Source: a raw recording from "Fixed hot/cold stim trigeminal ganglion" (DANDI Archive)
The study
The authors image neurons of larval zebrafish by two-photon microscopy while flowing water is warmed and cooled in a fixed sequence, to ask how they respond to hot and cold. The target here is the trigeminal ganglion, which holds the somatosensory neurons of the head.

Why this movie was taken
It is one of several planes (index 2) from fish 97, 6 days old, nac -/-, Elavl3-H2B:GCaMP6s; each plane had its own run. Nuclear GCaMP6s (grey) brightens as calcium rises. Single panel, 384 px wide, 0.434 µm per pixel; 198 frames, each averaging 13 raw frames (5.4 s), 0 to 1073 s, so brief events are blurred. Contrast is fixed; motion and bleaching are uncorrected. Sideways or depth shifts can mimic activity. The field may include neighbouring brain and ganglia; nothing is labelled, and the view may be rotated or mirrored. Water temperature: about 24.7 °C at 0 s, 19.2 at 79 s, 24.9 at 106 s, 30.3 at 165-176 s, 28.7 at 196 s, 33.1 at 227 s, about 32 at 255-310 s, 19.1 at 413 s, 18.3 at 498 s, 24.7 at 543 s, 25.4 at 628 s, about 32 at 663-736 s, 25.7 at 809 s, 24.3 at 869 s, 18.7 at 925 s, 18.3 at 972 s, 28.4 at 1023 s, 25.4 at 1053 s, 30.9 at 1073 s.

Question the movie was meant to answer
Does nuclear fluorescence in this plane change with water temperature, and if so where and when?

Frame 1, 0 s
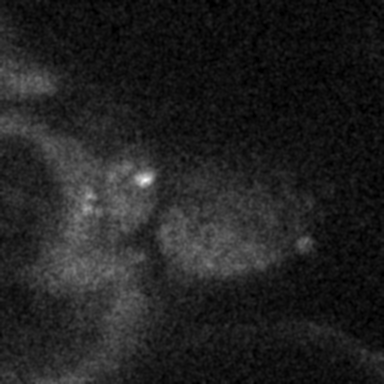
The system is a set of heat- and cold-sensing neurons in the larval head. Trigeminal neurons send one branch to free endings in the skin and another to the hindbrain. In other larval zebrafish work, TRPV1 lets some of them respond to warming; how they detect cold is less settled. Warming or cooling changes channel opening in the endings, spikes reach the soma, calcium enters and spreads into the nucleus, and H2B-bound GCaMP6s brightens. Nuclear calcium rises and decays slowly, so this reporter shows sustained drive better than single spikes. The temperature sequence will test which cells follow heating, cooling, or the change itself.

At about 24.7 °C, before the first cooling, most cells are dim. A compact oval cluster of packed nuclei, separated by a dark gap from a smaller cluster and a curving band of tissue, is probably the trigeminal ganglion, though another cranial ganglion is possible. Its nuclei are faint, slightly brighter along one edge, which could reflect expression or depth rather than activity. One nucleus in the smaller cluster far outshines its neighbours, and an isolated nucleus lies beyond the oval's far end. High calcium or strong expression could explain the bright one; only its later changes can tell.

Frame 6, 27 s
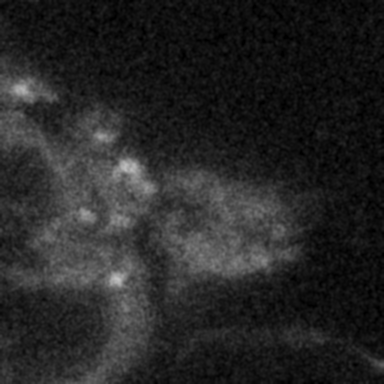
The imaged section is probably sliding to a different depth in the head, so these changes can't yet be read as cold responses. Neurons drop out and others come in while the anatomy itself changes. The oval ganglion fills out on its far side from the edge that was brighter at the start, the gap beside it changes shape, and the isolated nucleus beyond its end fades into the margin. Cooling alone would not redraw tissue borders.

The standout nucleus in the smaller cluster loses its brightness within about 11 s, while neighbours along the same edge come up. Falling calcium could do this, but so could the cell leaving the plane, so its fate does not settle whether it was active. A nucleus where the curving band meets the tissue beside the smaller cluster, and another just outside that cluster, are newly bright by 27 s. They could be active cells, perhaps early in the cooling, but steady expression entering focus is just as plausible. A response would have to recur with temperature once the anatomy holds still.

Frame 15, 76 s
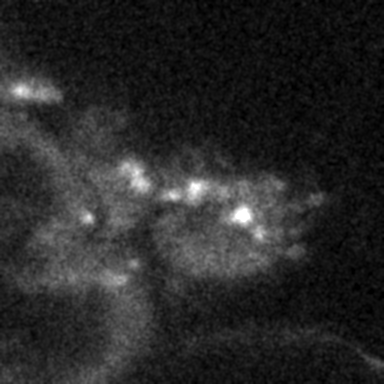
A few neurons in the ganglion are probably being driven by cold as the water nears its first minimum, about 19.2 °C at 79 s. One nucleus in the oval's far half rises from barely visible at 54 s to the brightest in the field at 76 s. Two along the edge facing away from the curving band follow from about 60 s, and a neighbour of the first comes up last. Sustained firing in cold-sensitive cells would raise nuclear calcium gradually like this, while most of the oval's packed nuclei near the opposite edge stay dim, so any response is sparse. In the smaller cluster, the site of the standout seen at the start relights by 76 s.

Depth drift still contributes: the oval's far end breaks into separate nuclei, and the bright nucleus where the curving band joins its neighbouring tissue, steady through 65 s, fades by 76 s as a small spot appears beside it. Yet the section looked broadly similar at about 33 s, when the oval's nuclei were dim, and runs at two other depths of this fish brighten the same part of the ganglion over the same seconds, so calcium is the better reading. Rewarming to 24.9 °C by 106 s offers a further test: cold-driven nuclei should dim in place.

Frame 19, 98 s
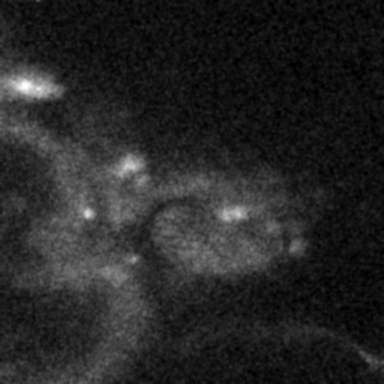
The ganglion's bright neurons lose their signal as the water rewarms, as cold-driven cells would once their endings stop firing. The smaller of the two nuclei along the oval's edge dims by 82 s, and its partner fades into a dim strip by 93-98 s. The brightest nucleus declines more gradually, and its outer neighbour is nearly lost by 93 s. In the smaller cluster, the standout's site peaks at 82-87 s, just after the coldest point, and has dimmed by 98 s. A group of nuclei outside the neural tissue is brightest near 98 s, lagging the minimum by about 20 s. Nuclear calcium clearing over tens of seconds could explain this.

Meanwhile a dark gap opens between that edge strip and the packed oval, the far-end nuclei thin out to mainly one isolated nucleus, and a new nucleus emerges on the inner side of the brightest. This resembles the compact starting anatomy, so the plane is probably drifting back as temperature recovers and the test set at 76 s is not perfectly clean. Drift could sharpen these changes but not easily create them, because the same sites were dim in similar anatomy at about 33 s. The steady small nucleus beside the curving band argues against uniform dimming.

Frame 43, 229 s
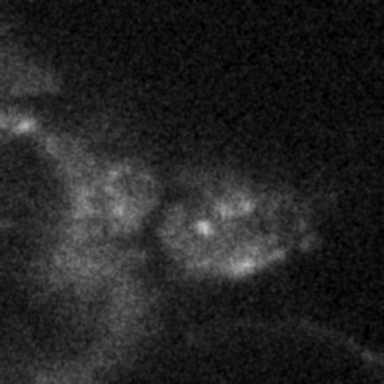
A few ganglion neurons may be starting to respond to heat as the water climbs to about 33 °C, above the roughly 30 °C plateau that recruited no obvious new cells. The clearest candidate lies on the oval's edge opposite the bright pair. It appears by 207 s, while the anatomy is still fairly stable, and by 229 s it is brighter, with a neighbour lit beside it. Heat-gated channels opening in the skin endings could recruit a sparse set like this.

A second nucleus, inside the oval's near half, appears only at 229 s. By then the smaller cluster has been redrawn, the long-steady nucleus beside the curving band is gone and a new spot sits on the band, so the section has probably shifted again. However, a separate run one depth step away lights the same near-half site during this warming, so heat drive is plausible there too.

The bright pair stays lit through the 30 °C plateau, which weakens a purely cold-driven reading; resting calcium or strong expression fits better. The smaller cluster's bright nuclei are lost by 120 s, as cold-driven cells would be, although drift could contribute.

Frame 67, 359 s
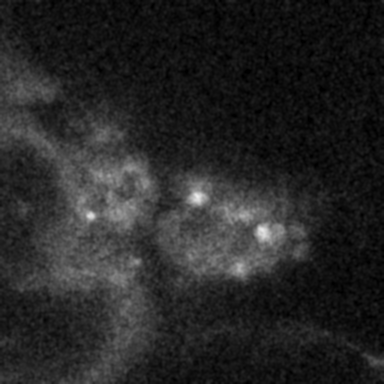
The ganglion appears to be switching from heat-driven to cooling-driven neurons, though drift still clouds the handover. During the hold near 32 °C, the heat candidate on the oval's edge brightens from 272 to 294 s and stays bright through 338 s while the tissue holds fairly still. This strengthens the case for sustained heat drive; its dimming by 359 s, as the water cools, fits slow calcium clearance. The near-half nucleus is brightest at 234-250 s, dips by 272 s after the tissue shifts at about 245-261 s, recovers at 283-305 s and is lost by 332 s as cooling begins. It therefore also tracks the heat, and a run one depth step away keeps the same site lit through this hold. Part of the smaller cluster brightens moderately over the same period.

As cooling proceeds, a far-half nucleus and its outer neighbour emerge faintly at 338 s; the inner one is intense by 359 s, joined by a nucleus on the edge nearest the smaller cluster. Their positions resemble the first cooling's candidates, so these cells may respond to falling temperature before real cold. The gap beside the edge strip and the small spot by the curving band return too, so refocusing onto the earlier plane could contribute, but runs at neighbouring depths also brighten in this region from about 340-350 s.

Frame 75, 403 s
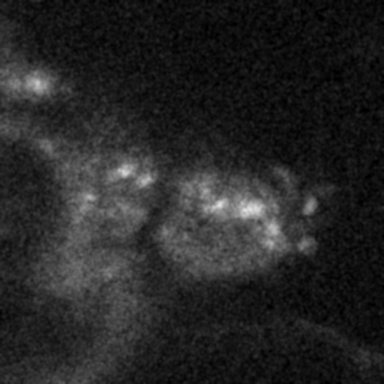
Cooling probably now recruits a row of ganglion neurons one after another as the water falls toward 19 °C. The nucleus on the oval's edge nearest the smaller cluster, already bright at 359 s, dims from 376 s, while one further along that edge builds from 365 s and another lights between them at 370 s. Staggered thresholds, or cells that answer the fall itself and then adapt, could produce this order. A nucleus on the smaller cluster's side facing the oval, at the site of the standout seen at the start, rises by 376 s too. Through 381 s the oval's outline and the gap hold fairly steady, which favours activity. The heat candidate on the opposite edge is nearly gone by 376 s, consistent with lost heat drive.

From 387 s drift weighs more. The far end breaks into separate nuclei, as in the first cooling, the small spot by the curving band is lost, and the smaller cluster is redrawn, with a second bright nucleus by 403 s. Edge recruitment and section change both recur with cooling, so recurrence in this plane alone cannot separate them. A run at another depth, however, also brightens along this edge and in the smaller cluster during the same fall, which a shift of one plane would not produce.

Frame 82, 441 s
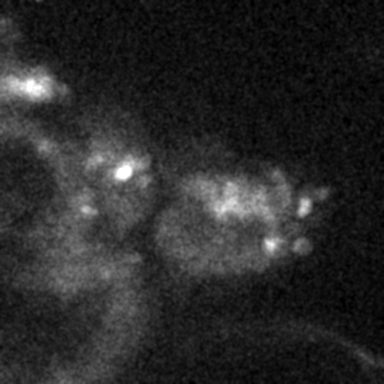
Once the water settles near 19 °C, activity in the ganglion probably shifts from cells that follow the temperature fall to cells driven by sustained cold. In the smaller cluster, one nucleus stays moderate through 414 s, then climbs to the brightest in the neural tissue by 436 s and stays there. Nuclear calcium building under steady firing would give this ramp. It lies about 9 µm from the site of the standout seen at 24.7 °C at the start. That site belongs instead to the neighbour toward the oval, which was bright during the fall and fades by 414 s, so the two may answer cold and cooling differently.

A nucleus on the curving band jumps by 425 s and fades through 441 s. The whole section slides about 2 µm to its extreme near 425 s and starts back, so this may be a cell passing through the plane rather than a calcium transient.

In the oval, the distinct edge row blurs into a broad group by 425 s while a compact far-end nucleus brightens by 441 s. Adaptation and new recruitment could do this, but altered cell outlines there, and new nuclei flanking the smaller cluster's bright cell, suggest continuing drift. The group of nuclei outside the neural tissue brightens steadily too; it does so in this cold step at every depth recorded in this fish, so it probably responds to cold.

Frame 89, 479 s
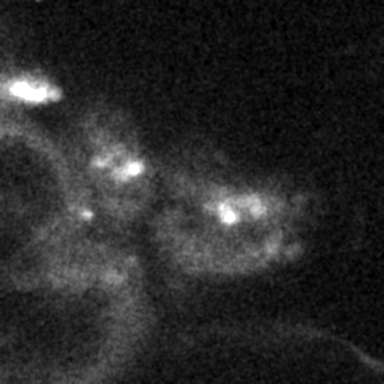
The ganglion is probably still receiving cold drive, but the section is sliding again while the water stays near 18-19 °C. The far-end nuclei fade together between 452 and 468 s, the oval's broad bright group resolves into separate nuclei, and the small spot by the curving band sharpens. This partly reverses the redrawing seen after 387 s, so depth cannot simply track water temperature, though a delayed thermal shift remains possible.

The best activity candidate lies on the inner side of that bright group. It keeps brightening from 468 to 479 s, while the oval's outline and the neighbouring bright nucleus change less. Calcium accumulating during sustained firing would fit, but so would a cell still coming into focus.

In the smaller cluster, the nucleus I linked to sustained cold at 441 s loses prominence from about 458 s, and its neighbour toward the oval becomes brightest. Because the water is still cold, that reading is weakened: adaptation or refocusing could explain the handover.

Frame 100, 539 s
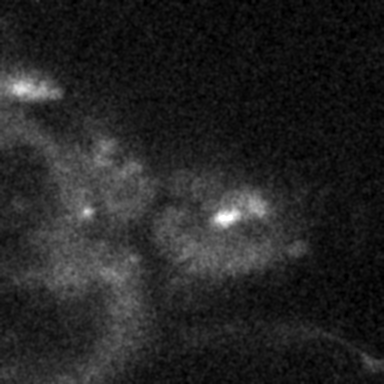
The smaller cluster is losing its bright signal as the water rewarms from about 18 °C to nearly 25 °C, as cold-driven neurons would once their endings stop firing. Its nucleus nearest the oval peaks around 490 s, while the water is still cold. By 517 s its neighbour toward the curving band is equally bright, then both collapse by 528 s. The group of nuclei outside the neural tissue, bright throughout the cold, dims as well. It does the same at every depth recorded in this fish, so it probably loses cold drive too rather than leaving the plane.

The speed of the pair's collapse makes me suspect the section as well as falling calcium. As the pair fades, a ring of dim nuclei appears beside it, and the oval returns to a compact shape with one isolated nucleus beyond its far end. The first rewarming brought similar anatomy. The small spot beside the curving band stays lit, so this is not uniform dimming.

The oval's inner nucleus, my cold candidate at 479 s, is still bright at 539 s. Slow nuclear clearance could hide a decline, so this does not yet tell against cold drive. A nucleus in the tissue joining the curving band is bright only at 490 s, probably a brief calcium transient unrelated to rewarming.

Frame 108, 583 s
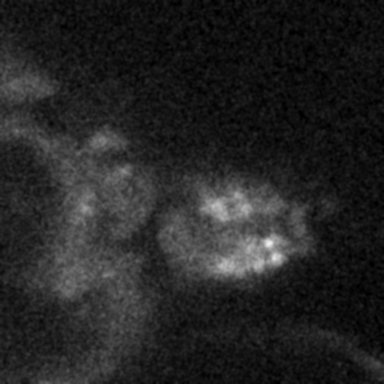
Many ganglion neurons probably fire together here without a thermal trigger, since the water stays near 25 °C. Until 566 s most of the oval's nuclei are dim. By 577 s nuclei across its far half and along the edge opposite the bright pair light up, while the curving band and the small spot beside it barely change. A struggle or touch stimulating the head skin could recruit mechanosensory endings this broadly.

Movement could also have moved the section: the oval's far end breaks into separate nuclei at 577 s, and by 583 s the smaller cluster is redrawn and the small spot blurs, so some later brightening may be cells entering the plane. This far-end breakup no longer needs cold to occur. Because the tissue around the ganglion is still in place at 577 s, the first flare is hard to explain by a shift.

Before that, the inner nucleus dims gradually through 566 s and its outer partner fades by 556 s, while the isolated far-end nucleus persists. Slow calcium clearance after rewarming fits, which supports cold drive there.

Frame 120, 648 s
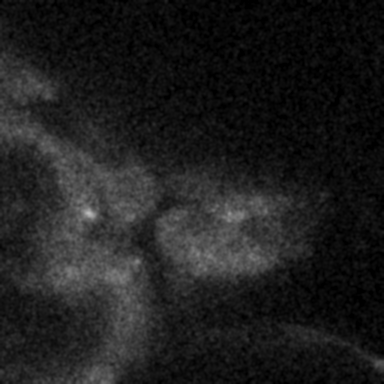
The ganglion's broad burst is ending, much as calcium would clear after a brief volley rather than sustained drive. Nuclei along the oval's edge opposite the bright pair collapse between 583 and 594 s, leaving mainly one near the far end, which fades by 637 s. The section is furthest displaced at 588 s, during that collapse, and has largely returned by about 599 s, when the small spot beside the curving band is sharp again. The edge nuclei that were lit at 577 s stay dim in the restored anatomy, so they really changed brightness, although part of the abrupt drop at 588 s may be cells leaving the plane.

The group on the pair's side narrows to two or three nuclei that stay bright through 637 s at about 25 °C, so their signal needs neither cold nor heat. They dim by 648 s as warming begins. Heat could silence tonically active cells, but the pair stayed lit through the earlier 30 °C plateau and the strip around it changes shape, so drift is at least as likely. No heat-driven nucleus stands out yet.

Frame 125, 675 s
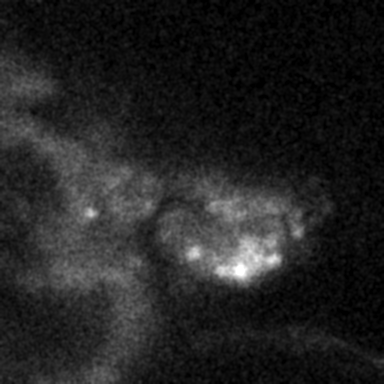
The ganglion is probably responding to heat in two steps: one neuron first, then a near-synchronous volley. As the water approaches its hold near 32 °C, a nucleus on the oval's edge opposite the fading pair emerges at 659 s and strengthens through 670 s while the surrounding anatomy stays fairly stable. A heat candidate arose on this edge during the first warming, so recurrence strengthens the case for heat drive, though I can't confirm it is the same cell.

Within one frame, at 675 s, many nuclei around it flare, with a separate one in the near half and another beyond the far end. Heat could recruit higher-threshold cells, but the burst at 577 s lit much of this edge, including the same near-half site, at 25 °C. A struggle, perhaps provoked by the heat, that stimulates touch endings is therefore equally plausible. Runs at other depths of this fish show similar volleys, several of them in warm water. The tissue outside the oval is almost unchanged in this frame, and the small spot beside the curving band barely brightens, which argues against both a section shift and a general brightening.

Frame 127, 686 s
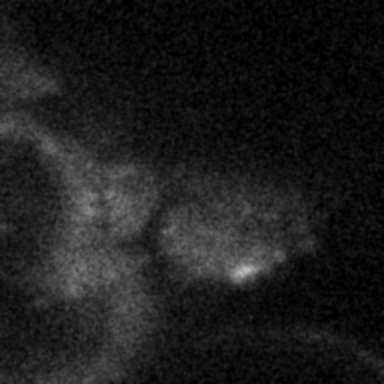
The ganglion's broad volley is already ending while the water is still near 32 °C, so it looks more like a brief discharge than sustained heat drive. The edge group narrows to two main nuclei by 681 s and essentially to one by 686 s. That survivor lies about where the volley was brightest, near the heat candidate of 659-670 s. If it is the same cell, continued heat-driven firing would explain why it outlasts its neighbours, though it is dimming too.

Calcium clearance cannot be the whole story. The near-half nucleus vanishes within one 5.4 s frame, fast for this slow nuclear reporter. In that same frame the small spot beside the curving band disappears, the strip across the oval fades and the smaller cluster is redrawn, so the section has probably slipped and carried cells out of view. A similar redrawing accompanied the first heating. One nucleus in the smaller cluster is bright only at 681 s: a short transient, or a cell passing through the plane.

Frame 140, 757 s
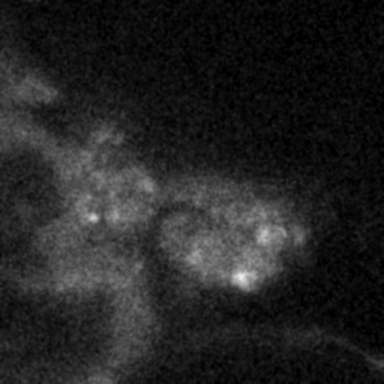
The ganglion's heat candidate probably isn't held on by heat: its signal falls while the water stays near 32 °C and returns around the start of cooling. The nucleus surviving on the oval's edge fades from 697 to 719 s, recovers by 735 s and is bright again by 746 s, assuming it is one cell. The oval's outline and the small spot beside the curving band, back by 697 s, stay fairly steady meanwhile, which favours real calcium changes. Adaptation to heat could explain the fall; the recovery needs renewed firing, perhaps spontaneous, or a slight depth change. My 686 s suggestion of continued heat drive now looks weak.

As the water cools, a far-half nucleus appears faintly at 746 s and brightens strongly by 757 s. A similar sequence at 338-359 s strengthens the case for neurons answering falling temperature while the water is still warm. The tissue around the oval has scarcely moved by 757 s, and a run one depth step away brightens this site in the same cooling, so calcium is the likelier cause.

The dimmer near-half cells that join at 757 s are a different matter. One sits where nuclei flared at 577 and 675 s, so this is probably a third, weaker volley rather than a cooling response.

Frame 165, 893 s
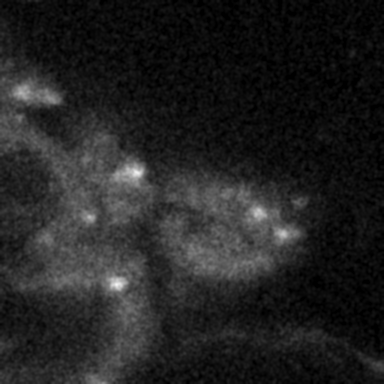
The ganglion's response to falling temperature probably fades as the water levels off near 25 °C. Its far-half group, with extra nuclei on the smaller cluster's side, stays bright through 801 s and dims by 828 s, as expected if these cells answer the fall and then adapt. A near-half nucleus in the strip across the oval follows the same rule: it lights by about 790 s as the water falls and fades after about 838 s. It sits where an edge nucleus lit in the second cooling, and a run at another depth lights that place at the same stage. The former heat candidate on the opposite edge dims by 779 s and is lost by 828 s.

Other cells light without an obvious thermal trigger. One in the gap is bright at 871 s only, a brief transient or a cell crossing the plane. A nucleus where the curving band meets its neighbouring tissue builds by 850 s, before the next cooling, and stays bright, so cold did not start it.

By 893 s, as cooling resumes, a far-half nucleus and one on the smaller cluster's outer edge brighten together. Early cold drive is possible, but both were bright before and the oval's outline shifts. The group of nuclei outside the neural tissue has brightened since about 800 s as the water cooled; the other runs show the same, so it reports temperature more than depth.

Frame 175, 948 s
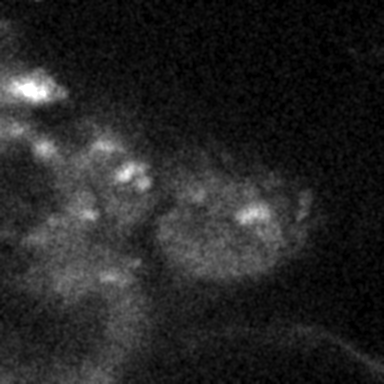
The ganglion contains cells that respond most strongly to the temperature fall itself, and others that may stay active as the water reaches about 18.7 °C at 925 s. The far-half nucleus strengthens through 920 s as neighbours join it. A near-half nucleus on the smaller cluster's side emerges at 904-910 s, becomes intense by 920 s, then fades almost completely by 948 s. With the oval's outline fairly steady from 904 to 920 s, that rise looks like real calcium. A nucleus in the same place lit and dimmed during the second cooling, and a run at another depth shows this site rising and fading over these seconds, which supports cells that answer the fall and adapt. The far-half nucleus only dips by 942-948 s and remains bright, so it may be less adapting.

From 931 s drift weighs more: the smaller cluster splits into separate nuclei, the small spot blurs, and an elongated body appears beyond the oval's far end. A nucleus on the curving band builds from 931 s and persists at 948 s. One also lit there near 425 s, again while the section was displaced, so repeated refocusing is the likelier cause. The group of nuclei outside the neural tissue brightens further, as it does in sustained cold at every depth recorded.

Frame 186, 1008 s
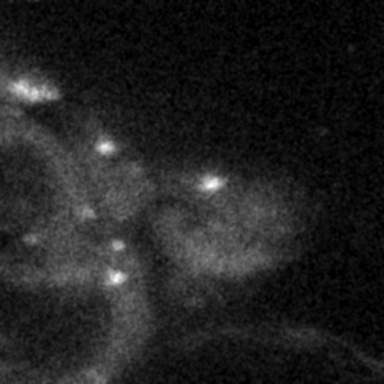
A ganglion neuron probably is driven by sustained cold here, then loses that drive as the water rewarms. The far-half nucleus strengthens from 948 to 970 s, near the 18.3 °C minimum, while the oval holds fairly steady. It dims through 980-986 s and is faint by 997 s, still in largely similar anatomy, so falling calcium is a good explanation. The smaller cluster's bright nucleus peaks earlier and declines from 970 s, perhaps adapting before rewarming. The curving band's nucleus is gone by 959 s, which weakens cold drive there.

A nucleus on the smaller cluster's outer side, lit since about 948 s, persists through the rewarming and is bright at 1008 s. Between 997 and 1008 s, one nucleus on the oval's edge and two beside the curving band also become sharp and bright. The smaller cluster and far end are redrawn simultaneously, much as in earlier rewarmings, so a slip to another depth probably contributes. Rewarming could still excite some of them.

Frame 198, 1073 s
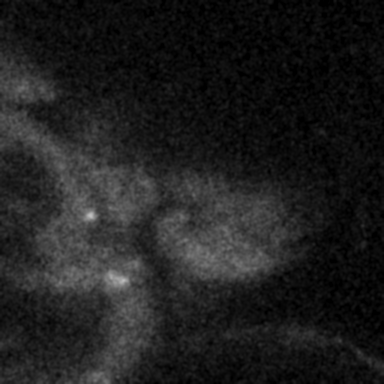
The ganglion ends the run quiet, with no sustained heat-driven neuron as the water dips from about 28.4 to 25.4 °C and climbs to 30.9 °C. From 1040 s its outline holds steady and its packed nuclei stay uniformly dim. The earlier heat candidates emerged nearer 32 °C, so a higher threshold is plausible, though the slow nuclear reporter may also lag this last rise.

The sharp nuclei of 1008 s, on the oval's edge and on the smaller cluster's outer side, dim by 1019 s and are gone by 1029 s, around the warm peak. Falling calcium and a slide of the section could both contribute. The group of nuclei outside the neural tissue dims with the loss of cold, as at the other depths recorded.

One nucleus inside the oval rises modestly from about 1018 s, peaks near 1029 s and fades by 1040 s, around the 28.4 °C peak. Runs at two neighbouring depths show nuclei at about the same place lit at the same stage, so a brief response to rewarming is more likely than a cell crossing the plane.

Over the run, sparse responses to falling temperature and cold remain the best-supported, with fewer cells favouring heat; depth shifts still leave individual cells provisional.

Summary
Trigeminal neurons sense temperature through free endings in the skin. Spikes reaching the soma raise nuclear calcium, which H2B-GCaMP6s reports slowly. The oval, probably the trigeminal ganglion, is dim at 0 s. A few of its nuclei brighten during the first cooling (54-76 s) and fade on rewarming (82-98 s). In the first warm hold near 32 °C, a near-half nucleus lights (229-305 s) and an edge nucleus stays bright (272-338 s). As the water then cools, a far-half nucleus becomes intense (359 s) and an edge row lights in sequence (365-381 s). In steady cold, nuclei of the smaller cluster and a group outside the neural tissue take over, then collapse on rewarming. The far-half and edge sites brighten again in the third (757-838 s) and fourth (893-920 s) coolings, and one far-half nucleus peaks near the coldest point (970 s). Broad volleys occur at 577 s, near 25 °C, and at 675 s and weakly at 757 s, in warm water. The ganglion ends quiet (1040-1073 s). The section shifts repeatedly, partly with temperature, so some changes are cells entering or leaving the plane.

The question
Yes, in part. The clearest changes are in cold: the smaller cluster (correlation with temperature about -0.7) and the group outside the neural tissue (about -0.8), both brightest near 440-520 and 890-990 s. In the oval, sparse nuclei answer cooling: the far-half site at 338-359, 746-757 and 904-920 s, the edge row at 365-381 s, and the cold-peaking nucleus at 948-997 s. Drift alone does not explain these: tissue of broadly matching anatomy at 23-26 °C lacks most of the bright nuclei, separate runs at other depths of this fish brighten the same regions at the same stages, and quiet tissue changes little in overall brightness. Another fish also has cold-brightening nuclei in its ganglion. Heat responses are fewer in this plane but real candidates exist. The near-half nucleus is lit only in the first hot hold and recurs in a neighbouring run. The edge nucleus rises at 207-338 and 659-670 s but later fades in steady warmth. Deeper runs show strong heat responses in the smaller cluster. Depth was not controlled, so tuning and thresholds of single cells cannot be assigned.

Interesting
1. A far-half site brightens while the water is still warm but falling (359 and 757 s), and a near-half edge site peaks during each later fall and fades even when cold persists. These cells may sense rate of change rather than absolute cold, unlike cells that stay lit in steady cold. Confidence is moderate, because the edge site repeats this in a run at another depth. Volumetric imaging with registration, using ramps of different speeds and start temperatures, would test it.

2. Many nuclei light together at 577 s without a thermal trigger, and again at 675 s and weakly at 757 s. Each flare starts before the tissue shifts and is followed by a shift within about 10 s, so these volleys could be touch endings excited by a struggle. I am fairly confident that they are neural but unsure of the cause; several volleys in the other runs fall in warm water, so heat may provoke struggling. Tail or muscle recording, paralysis and gentle touch would separate the causes.

3. The group of nuclei outside the neural tissue brightens severalfold in each cold period at every depth recorded, and lags temperature by tens of seconds. It may be a cold-responsive sensory group, but its identity is unknown. Confidence in the response is high and in its meaning low. A calcium-insensitive nuclear marker and anatomical labels would settle both.

